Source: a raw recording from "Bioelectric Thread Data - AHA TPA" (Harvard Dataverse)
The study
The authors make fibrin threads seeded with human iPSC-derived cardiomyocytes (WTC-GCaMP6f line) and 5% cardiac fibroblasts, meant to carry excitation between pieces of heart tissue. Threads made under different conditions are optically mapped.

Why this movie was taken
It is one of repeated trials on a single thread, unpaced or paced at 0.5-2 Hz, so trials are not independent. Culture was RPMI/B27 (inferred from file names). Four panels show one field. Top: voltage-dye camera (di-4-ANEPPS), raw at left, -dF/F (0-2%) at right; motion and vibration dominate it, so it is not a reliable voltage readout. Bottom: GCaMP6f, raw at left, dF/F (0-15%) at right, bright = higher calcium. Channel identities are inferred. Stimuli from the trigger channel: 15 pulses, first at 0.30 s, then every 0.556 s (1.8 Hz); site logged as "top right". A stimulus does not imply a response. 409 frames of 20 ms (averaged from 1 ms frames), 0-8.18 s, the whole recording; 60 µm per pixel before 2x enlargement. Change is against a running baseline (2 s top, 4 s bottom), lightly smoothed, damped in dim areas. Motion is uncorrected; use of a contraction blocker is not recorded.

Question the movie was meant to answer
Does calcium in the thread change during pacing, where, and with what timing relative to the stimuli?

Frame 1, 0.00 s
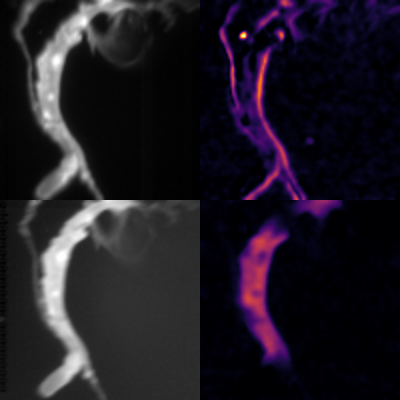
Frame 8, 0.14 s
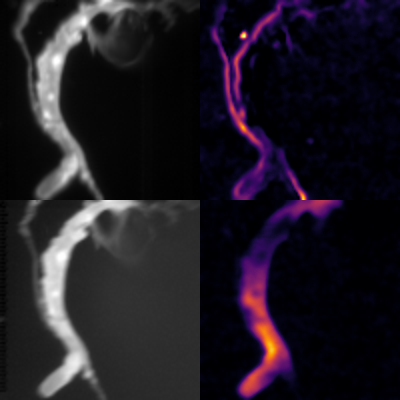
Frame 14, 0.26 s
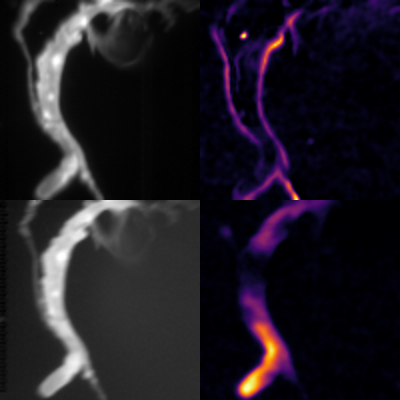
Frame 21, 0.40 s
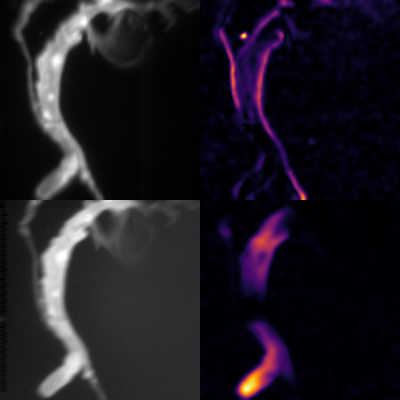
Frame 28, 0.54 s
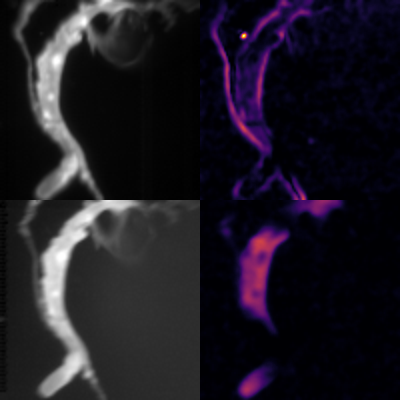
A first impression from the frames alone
The first two transients look like a fast-then-slow pair, suggesting an unfilmed dropped beat just before recording. Seen: in the kymograph across the taper and fork, peaks 1 and 2 are about 0.63 s apart, longer than the 0.556 s pacing interval. The only comparable stretch is between the two beats after the filmed pause, at about 0.67 s; later intervals return to about 0.55 s. If earlier pulses were regular (about -0.81 and -0.26 s), wave 1 at 0.00 s is about 1 mm further along than the steady wave at a similar phase (7.24 s). Wave 2 at 0.26 s lies about 1 mm behind the steady wave at 7.48 s in the arch and shoulder. Inference: wave 1 may have followed a hidden pause, wave 2 was delayed at the arch, and the wave from the 0.30 s pulse then blocked, a possible 3:2 Wenckebach group before the thread stabilised at 1:1. The alternative is that unrecorded pulses had a different phase, so the first recorded pulse was premature. All values are estimates from contact sheets.

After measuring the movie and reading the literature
Early beats before one wave is blocked
In one lab-grown thread of human heart cells paced 1.8 times a second, the first filmed wave reaches the end early, the second is slowed along the lower arch and the third stops there; two repeat films block at the same place as the thread stops skipping every other beat, though whether this film began that way was not recorded.

What came before the first filmed wave was not recorded, and no test available can recover it. The edge timing also argues against a perfect match with the repeat films. Within those limits, the first reader's timing is real and the proposed cause is only partly supported.

The thread carries a slow calcium wave from the paced end, round an arch and down to a blunt stub. In this one movie, waves 1 and 2 reach the stub tip 0.681 s apart, although pulses come every 0.556 s. Wave 2 enters the field on time, then falls about 100 ms behind the later steady rhythm between 0.7 and 2.2 mm. The next wave, from the 0.30 s pulse, enters on time and is lost in that stretch. Wave 1 is early at the tip, though it is 34 ms late at 4.3 mm by its peak. The edge keeps the same rhythm through the start of the film, so a premature first recorded pulse is not supported.

Tip transients grow with the rest before them. Wave 1's size suggests 0.77-0.80 s of rest, with cross-movie errors up to 48 ms, whereas beats straight after a block had 0.87-0.90 s. That speaks against, but does not exclude, a single dropped beat just before.

Both other 1.8 Hz trials, on the same thread, start in 2:1 conduction and film the exit. Tip intervals run 0.79, 0.69, a block at 0.87-0.88, then 0.70 s, and 019 agrees from the second step. All 3 of 3 trials block at the same site. In each, the blocked wave would have reached the shoulder only 0.45-0.48 s after the previous one, while every scoreable conducted wave had at least 0.53 s.

The route to that short interval differs. In 020 and 021 the blocked wave arrives early at the edge, and the arch delay before it, 0.274 s, is only about 10 ms over steady. In 019 the blocked wave is on time and the preceding one is late in the arch. A progressive arch delay is therefore not a shared mechanism, and another upstream history for 019 stays plausible. I put exit from 2:1 at about one half.

Two trials at 1.0 and 1.2 Hz conduct every pulse, with interval spreads of 1-2 ms, so averaging and region choice did not create the shifts. Refractoriness at a weak site is a fitting explanation, but no usable voltage signal tests it.

Rate-dependent 2:1 responses and a Wenckebach-like delay are already reported in human stem-cell heart tissue, and block at heterogeneities is modelled. What is left is the localisation of one weak site and two filmed exits from 2:1, in one thread. No source paper was found.

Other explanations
(a) Wave 1 directly followed one dropped beat in otherwise 1:1 pacing, the first reader's reading: about 17%. For: a late wave 2 and then block are real, and 3:2 counts cannot be excluded. Against: post-block beats in 3 of 3 trials have gaps of 0.87-0.90 s; wave 1's amplitude is 0.905 of one and its tip delay 88 ms longer. One calibration error (+48 ms) is large enough to weaken this.

(b) Another history upstream of the field, for example alternating or 3:2 failure at the unseen proximal end: about 31%. For: the edge mismatch and the different arch delay. Test needed: earlier recording; cannot be run.

(c) Pacing restarted or out of phase before 0.30 s: about 2%. Against: edge falls lie on the lattice through the start, and waves in progress at t=0 in 4 of 4 other paced movies are in phase. Only the pulse at -0.256 s is tested; earlier ones are extrapolated.

(d) Display, bleaching or motion artefact: <1%. Raw pixels used; no duplicated frames; background under 1%; 027 and 007 give 1-2 ms interval SD with the same method. Averaging 1 ms to 20 ms frames and 5-px discs limits precision to roughly 10 ms (inference) and could not make shifts of 50-100 ms. A 2D projection could hide depth, but not shift one beat relative to the next.

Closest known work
Nearest opened: PMC12477673 (passages). hiPSC-CM mini-EHTs; paced directly, some followed 2:1 at 2.9-3.3 Hz; implanted in rabbit heart, 2:1-4:1 coupling and, in one preparation, a Wenckebach-like progressive delay. Same: human iPSC-CM tissue, calcium readout, 2:1 and progressive delay. Differs: host-to-graft coupling, no delay site along a strand. Left as new: localisation of one block site along a thread, and filmed exits from 2:1 to 1:1.

PMC4935945 (opened, passages): simulations of 'dynamical Wenckebach' 1:2 block at a heterogeneity, spreading toward the source; cites Fox et al. on block in dog Purkinje fibres. Same: rate-dependent block at a heterogeneity. Differs: model; block grows rather than resolves.

PMC5832261 (abstract only): short-term action-potential memory in a model; a lead for adaptation, not a test. PMC11604727 (abstract only): history of Wenckebach periodicity.

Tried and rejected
Wave 1 edge-to-shoulder delay: not recorded. Wave 1 as a rested 2:1 beat: normalised tip amplitude would be about 1.12-1.15, observed 0.905; rejected. Wave 1 after an ordinary 1:1 interval: about 0.6; rejected. First recorded pulse premature: rejected by edge phase. 019 as an exact copy of 020/021: rejected (edge about 70 ms apart, arch delay about 0.33 vs 0.274 s). My earlier claim that increasing arch delay explains the block in all three trials: withdrawn after a check. A test of other foot thresholds did not complete and is not used. Voltage panel not used. No 1 ms data or earlier stimulator log.

